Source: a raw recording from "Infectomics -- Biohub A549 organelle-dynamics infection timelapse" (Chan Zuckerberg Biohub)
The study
Live human lung adenocarcinoma cells (A549) carrying fluorescent organelle reporters are imaged in 3D over time on Mantis, a label-free and light-sheet microscope, with or without flavivirus infection. With this marker, the wells filmed were an uninfected control (C1) and Zika virus at MOI 5 (C2).

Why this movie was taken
It is one of six control fields from well C1, which received no virus or vehicle; it was not chosen for any event and may be uneventful. Top panel: fluorescence, green = G3BP1 (cytosolic; gathers in stress granules), magenta = mCherry viral infection sensor. From general knowledge, not the record, such sensors are anchored in the endoplasmic reticulum and move into the nucleus once cut by the viral protease. Bottom panel: label-free phase of the same field, one plane. 66 frames, 10 min apart, 3 to 13.83 h after the other wells were infected; 0.187 µm per pixel. The fluorescence projection may not span the whole cell depth; gamma is 0.7, contrast is fixed and bright parts can saturate. Bleaching, drift and focus are uncorrected. Fields of one well can overlap.

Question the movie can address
Without virus, how do the distribution and brightness of G3BP1 and the sensor, and the cells' shape and behaviour, compare over time?

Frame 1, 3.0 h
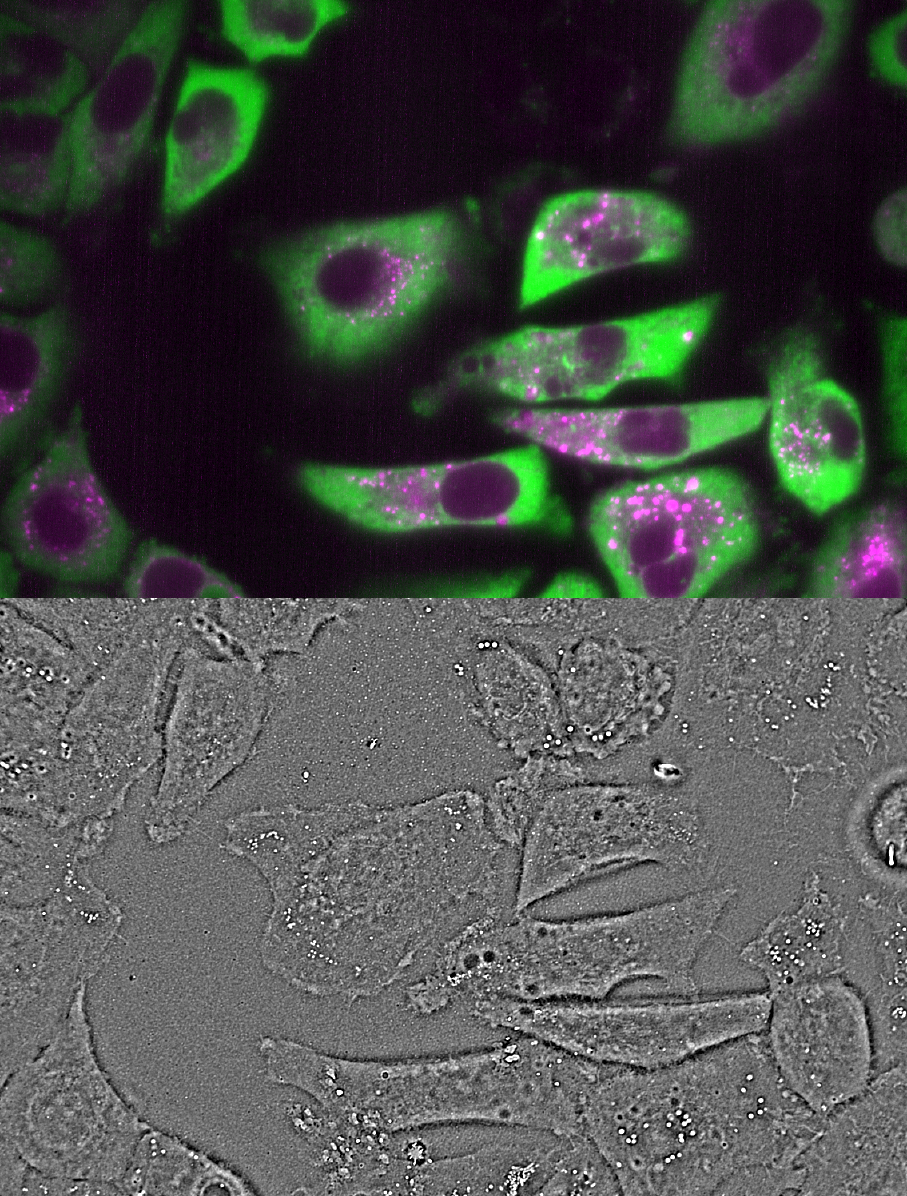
These are A549 cells, a lung adenocarcinoma line that grows as a migratory, patchy epithelial sheet, here without virus. G3BP1 is an RNA-binding protein that normally stays dispersed in the cytosol. When stress stalls translation and releases mRNA from ribosomes, it condenses with that RNA into stress granules. The sensor, by its general design, is held at the ER until a flavivirus protease frees it to enter the nucleus. This control shows how both reporters behave with no protease present.

The cells are at baseline: G3BP1 fills the cytoplasm smoothly and is largely kept out of the nuclei, with no clear stress granules. Nuclei carry only a faint sensor signal, so nothing suggests cleavage. Much of the sensor sits in puncta clustered beside the nucleus, most heavily in a polygonal cell with a lobed nucleus, the spindle-shaped cell above it and a cell cut by the field's edge. These are probably lysosomes, where mCherry is known to keep fluorescing [PMC3931630], though ER aggregates are possible.

Expression varies widely, and two adjoining cells visible in phase have almost no reporter. One elongated cell contains round vacuoles that exclude G3BP1. Most cells are spread, with open substrate to move into; one at the field's edge is rounded, either entering mitosis or detaching. Refractile phase granules are probably lipid droplets.

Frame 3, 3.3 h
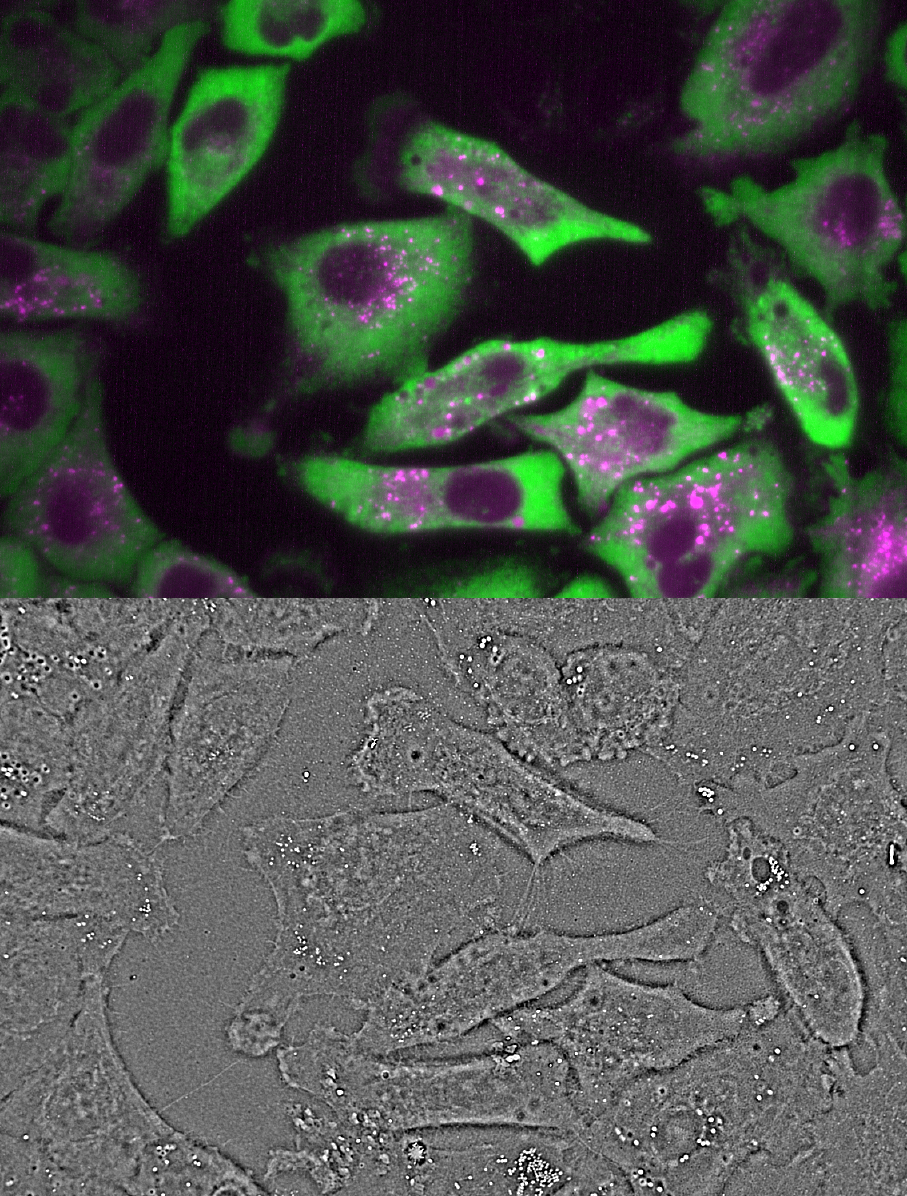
Several cells are migrating quickly. The uppermost central cell shifts roughly 18 µm in 20 min, extending a thin, ruffled lamellipodium ahead and leaving retraction fibres behind. Actin assembly probably pushes the front while myosin contraction and adhesion release free the rear. The vacuolated cell's rear draws out into a narrow stalk with a broad end, as though still anchored while its body advances. The spindle below it first shortens, then respreads with several points, so its polarity is being reset. Near the other edge, an ovoid cell elongates and crawls off behind a ruffled front.

G3BP1 looks brightest in compact rear ends and dim in thin fronts, so its brightness probably follows cell thickness rather than local recruitment. No clear stress granules form, even with this remodelling. Sensor puncta travel with the cell bodies, and nuclei show no convincing accumulation.

A spread, ragged-edged cell now occupies the rounded cell's place. This weakens the earlier suggestion of mitotic entry or detachment: it probably reflattened, perhaps after an unseen division, although a neighbour could have moved in.

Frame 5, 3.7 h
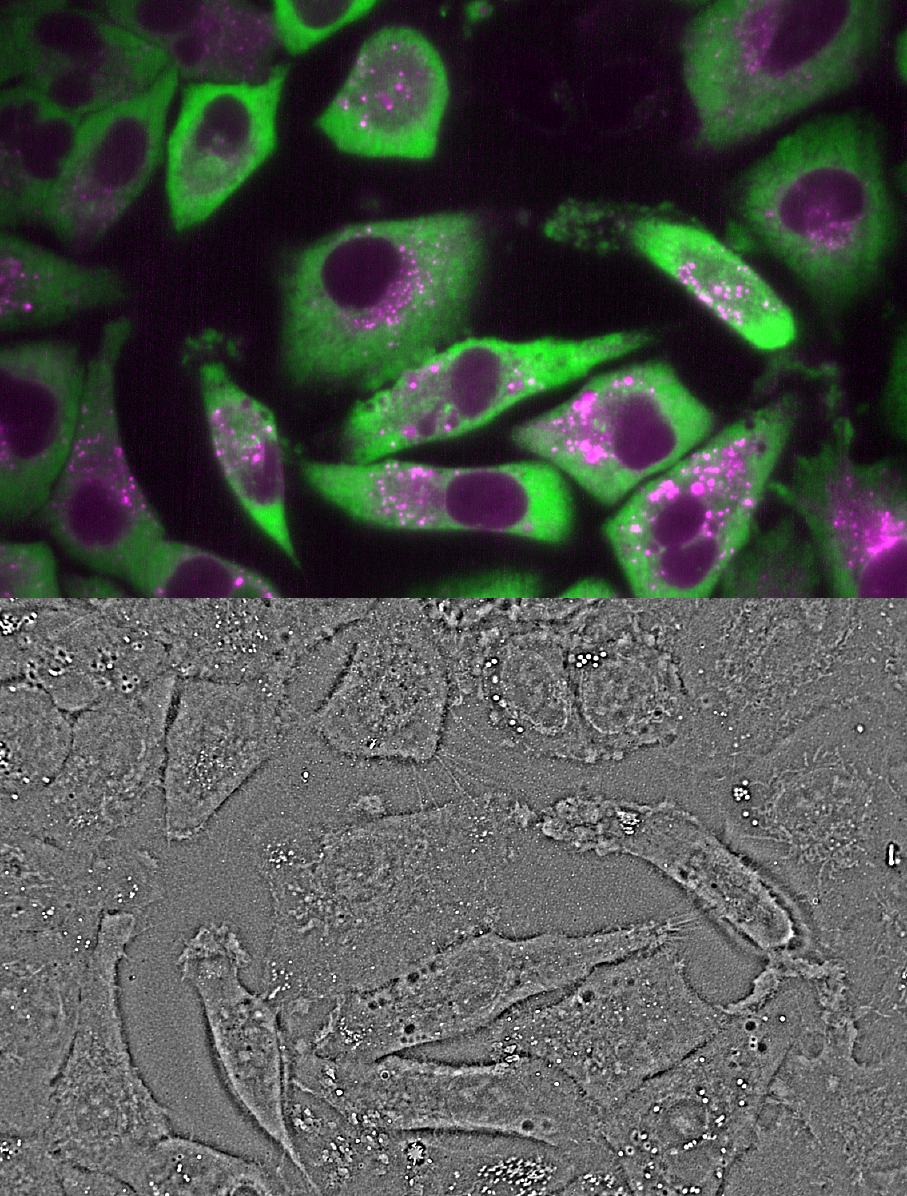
Migration stays fast but differs from cell to cell. The uppermost central cell crawls about 27 µm further in 20 min, pulls in its tail and becomes compact beside the two reporter-poor cells, leaving taut retraction fibres behind. The ovoid cell veers into open substrate behind a ruffled front, and a neighbour extends a lamellipodium toward the space it left. A narrow spindle-shaped cell crawls in from below the field, ruffles first.

The vacuolated cell barely travels. A ruffled side lobe appears near the base of its stalk but is gone ten minutes later, when the stalk has merged into a shorter taper. Rival protrusions probably competed until one lost Rac-driven actin assembly, while the anchored tail was drawn in.

G3BP1 looks speckled in the ovoid cell's front, but phase shows ruffles there, so these are probably cytosol-filled folds rather than stress granules. Cell bodies stay smooth, and the sensor stays mainly in perinuclear puncta without clear nuclear gain.

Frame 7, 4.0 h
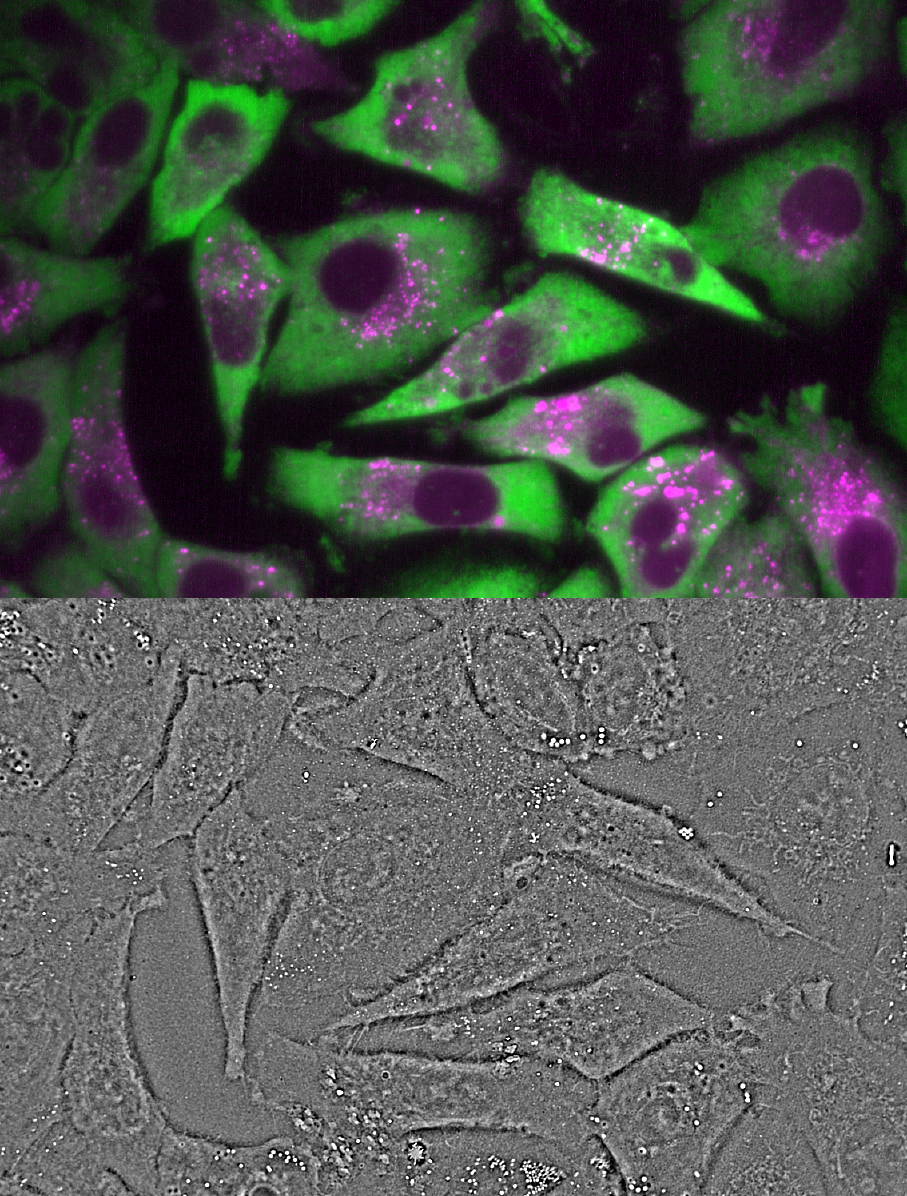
The cells keep switching polarity, and the clearest case is the vacuolated cell. Its former stalk end opens into a broad lamella while the opposite end narrows to a tail, so the stalk was not simply an anchored rear being drawn in, as I suggested earlier: front and rear have exchanged. Rac-driven actin assembly probably moved to that end while RhoA–myosin contraction took over the other.

The ovoid cell's ruffled front flattens into a smooth lamella, and its G3BP1 speckles vanish within 20 min. This supports cytosol-filled folds over granules. The spindle-shaped cell from below advances about 20 µm, reaches its neighbours and loses its ruffles, perhaps through contact inhibition of locomotion. The cell with the lobed nucleus retracts its long protrusion late in the interval, as a neighbour pushes out a toothed edge nearby.

G3BP1 dims as the uppermost central cell respreads, again fitting thickness. No clear stress granules form. One cell's nucleus looks indented and hazy with sensor on one side, more likely overlying cytoplasm than import.

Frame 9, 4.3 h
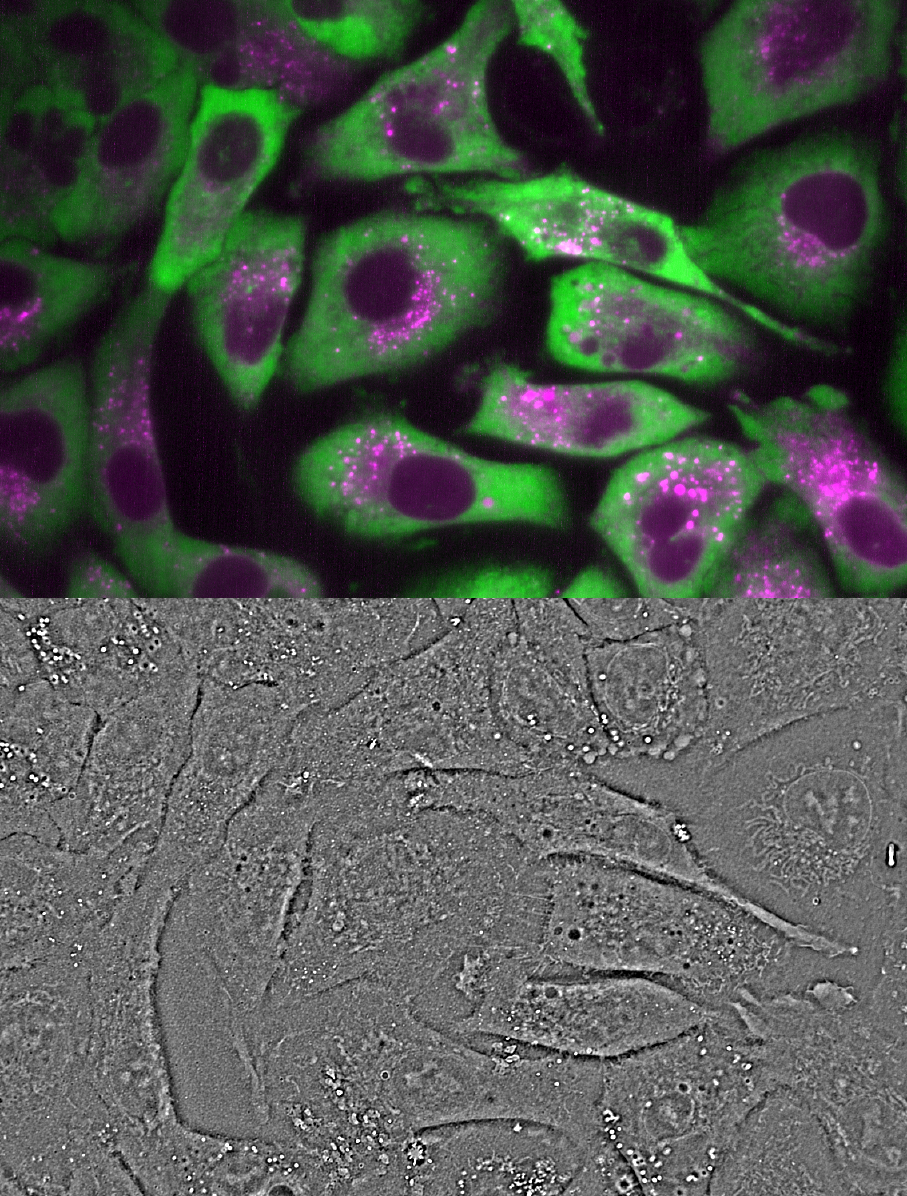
The vacuolated cell completes its reversal by releasing its new tail. The tail tip recoils about 28 µm in the first ten minutes, then the rear follows more slowly as the body crawls on and its nucleus moves roughly 25 µm overall. Such abrupt shortening suggests that myosin tension overcame weakening adhesions. G3BP1 and the vacuoles crowd into the blunt rear, again as expected if cytoplasm is piling up there.

The bright cell above is at the opposite stage: its front pushes out thin ruffles while its rear stretches into a long tail that is probably still anchored. The spindle below elongates, then shortens and ruffles at one end, so its polarity remains unsettled. Beside the reporter-poor cells, a narrow process advances about 12 µm.

No clear stress granules form even during recoil. In the spindle, the sensor haze over the nucleus fades and then returns, which favours overlying cytoplasm over import.

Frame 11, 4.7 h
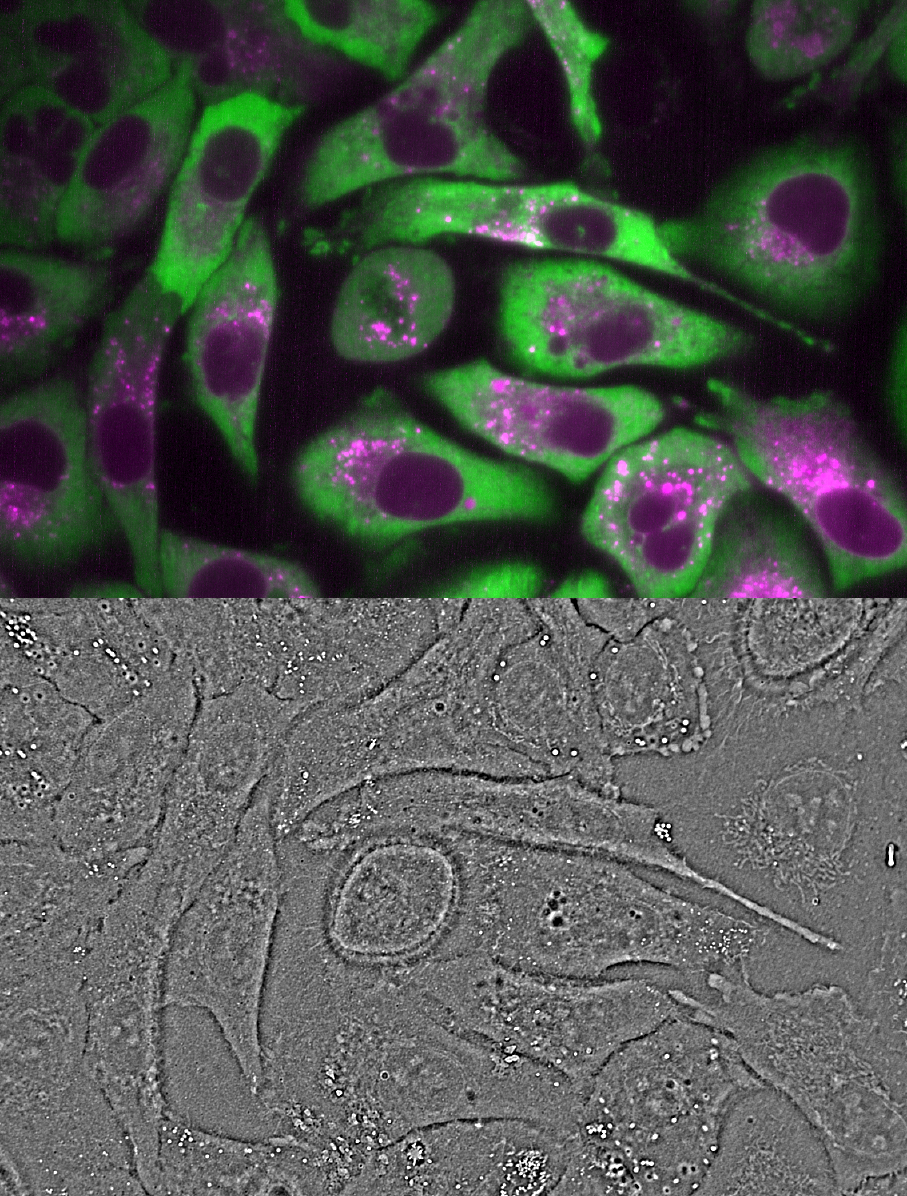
The large central cell has entered mitosis. It is spread with an intact nucleus at 4.5 h, but by 4.7 h it has rounded to roughly 23 µm across. Its sharp nuclear boundary is gone, G3BP1 fills most of that space, and sensor puncta surround a small irregular G3BP1-poor patch, probably condensed chromosomes. In mitosis generally, CDK1 drives envelope breakdown, while cortical tension and osmotic swelling round the cell. A cell at the upper edge also rounds, trailing retraction fibres, probably for the same reason.

G3BP1 stays smooth, without clear granules, but is not brighter in the rounded cell. Thickness alone therefore does not predict brightness; mixing into nuclear space and limited imaging depth may contribute. Reporter entry here reflects lost compartment boundaries, not protease cleavage.

The bright cell's nucleus advances about 11 µm while its tail stays anchored. The vacuolated cell's blunt end pushes back out about 7 µm, so the reversal I called complete was not stable.

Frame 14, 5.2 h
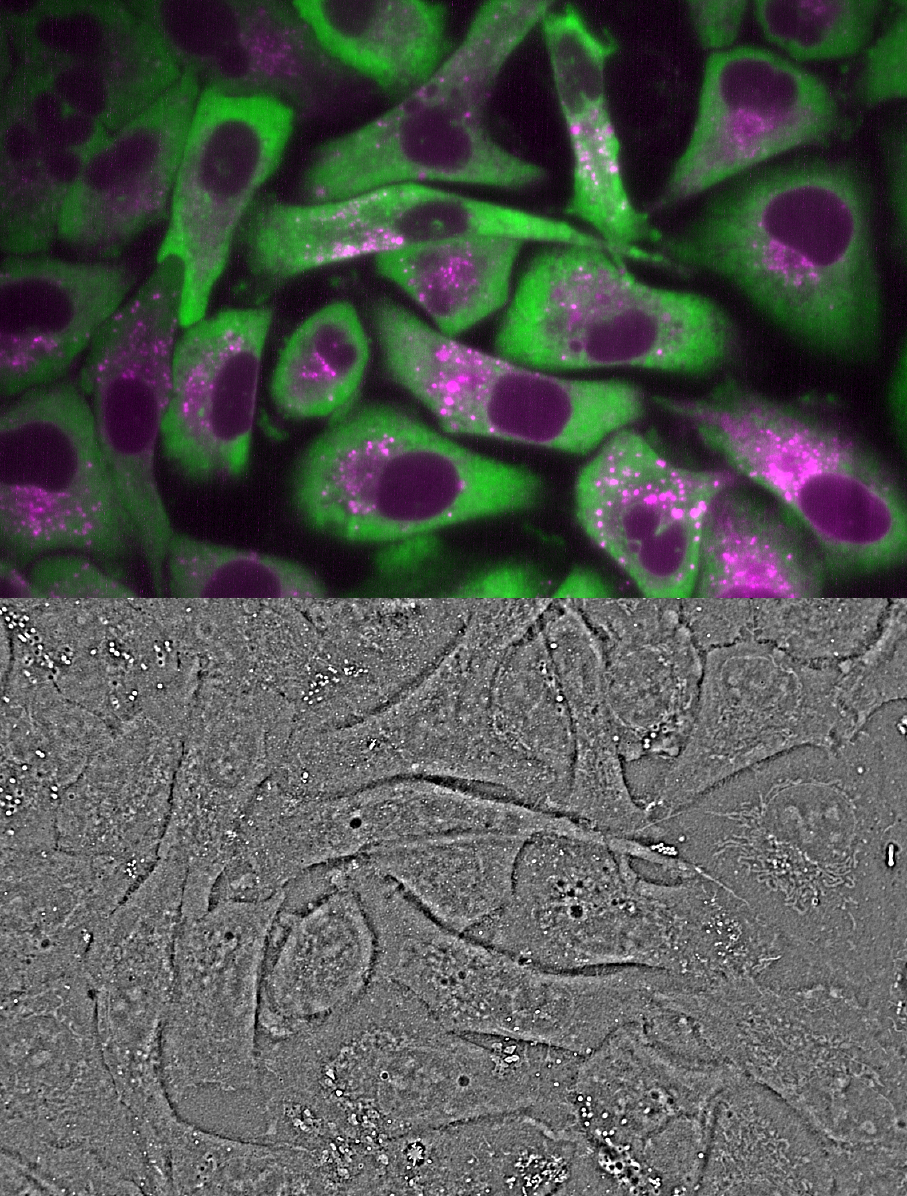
The central mitotic cell has divided. By 4.8 h it is two strongly blebbing bodies, and by 5.0 h both daughters are smooth-edged and reattaching. Anaphase and ring constriction fell within a single ten-minute gap. Such blebs are typical of mitotic exit, when actomyosin pressure detaches membrane from the cortex. By 5.2 h the daughters are respreading, and a G3BP1-poor nucleus is distinct in one and fainter under the puncta in the other, as expected once nuclear envelopes rebuild. Both inherit sensor puncta, which gather beside or over the nuclei, probably along microtubules. No clear stress granules accompany division.

The rounded upper-edge cell also blebs, then a spread cell with a lobed nucleus appears there and a second lies at the field's edge. This supports division, though cytokinesis itself was not captured.

The bright cell's tail recoils over 20 µm by 4.8 h, leaving a thin retraction fibre. Its nucleus ends about 27 µm ahead, suggesting that rear release freed the body to advance. The narrow process between the reporter-poor cells proves to be the front of another bright, spindle-shaped cell, which crawls in until its tip reaches the vacuolated cell.

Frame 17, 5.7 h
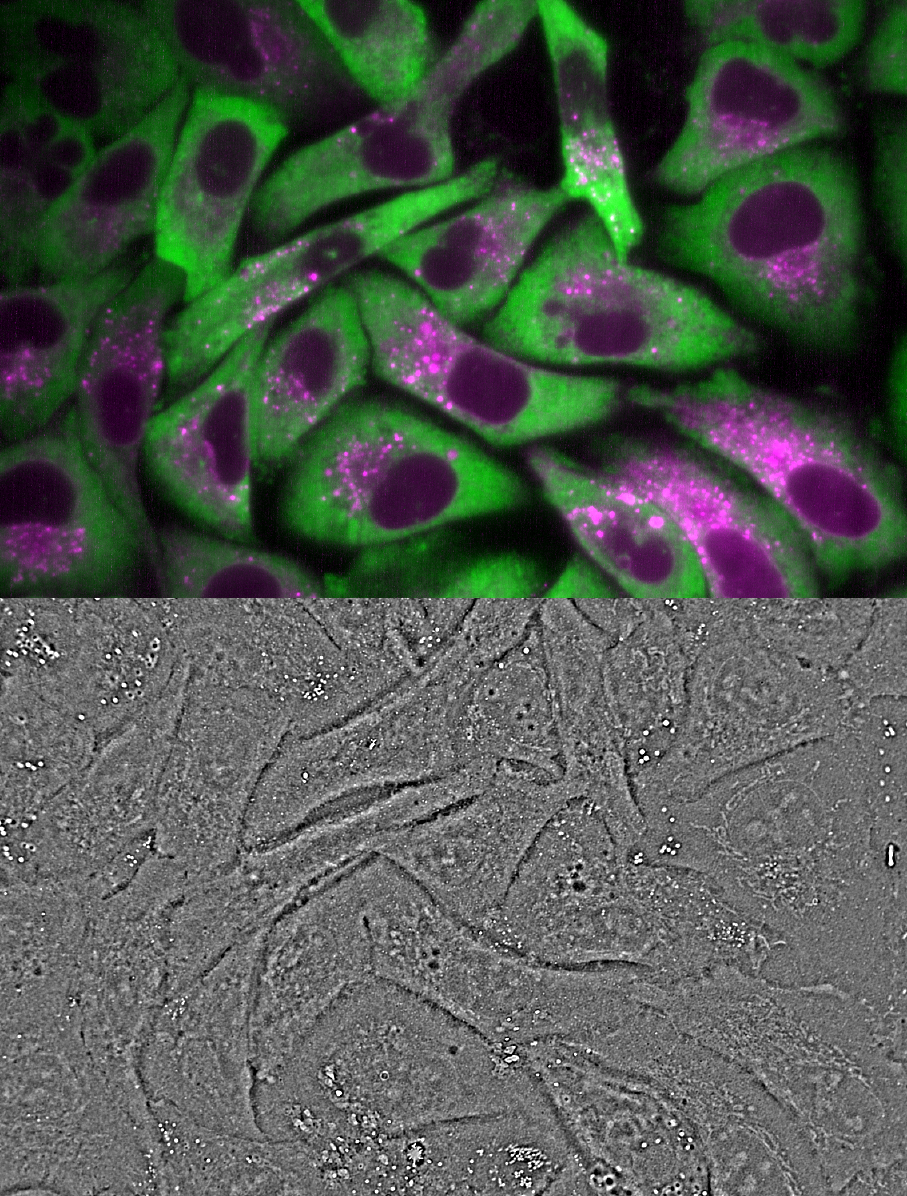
The two daughters are completing their return to interphase. They flatten from compact bodies into angular, spread cells touching their neighbours, while their G3BP1-poor nuclei enlarge and sharpen, one reaching about 10 by 13 µm. Chromatin decondensation and restored nuclear import probably drive this growth. One nucleus looks lobed at 5.3 h and bean-shaped by 5.7 h, perhaps as the reformed envelope expands and rounds. Sensor puncta over that nucleus shift to its side, so they were overlying cytoplasm, not imported reporter. G3BP1 dims in the daughter that thins most, again fitting thickness.

The long spindle above them releases its tail, which recoils by at least 25 µm in ten minutes. Its nucleus moves roughly 20 µm over the interval, about half of it during the recoil, as its opposite end slides between neighbours. The shortened rear soon ruffles and re-extends a thin process, so release did not fix its polarity.

A sensor-rich cell crawls in from below. Recovery from division and tail recoil both proceed without clear stress granules.

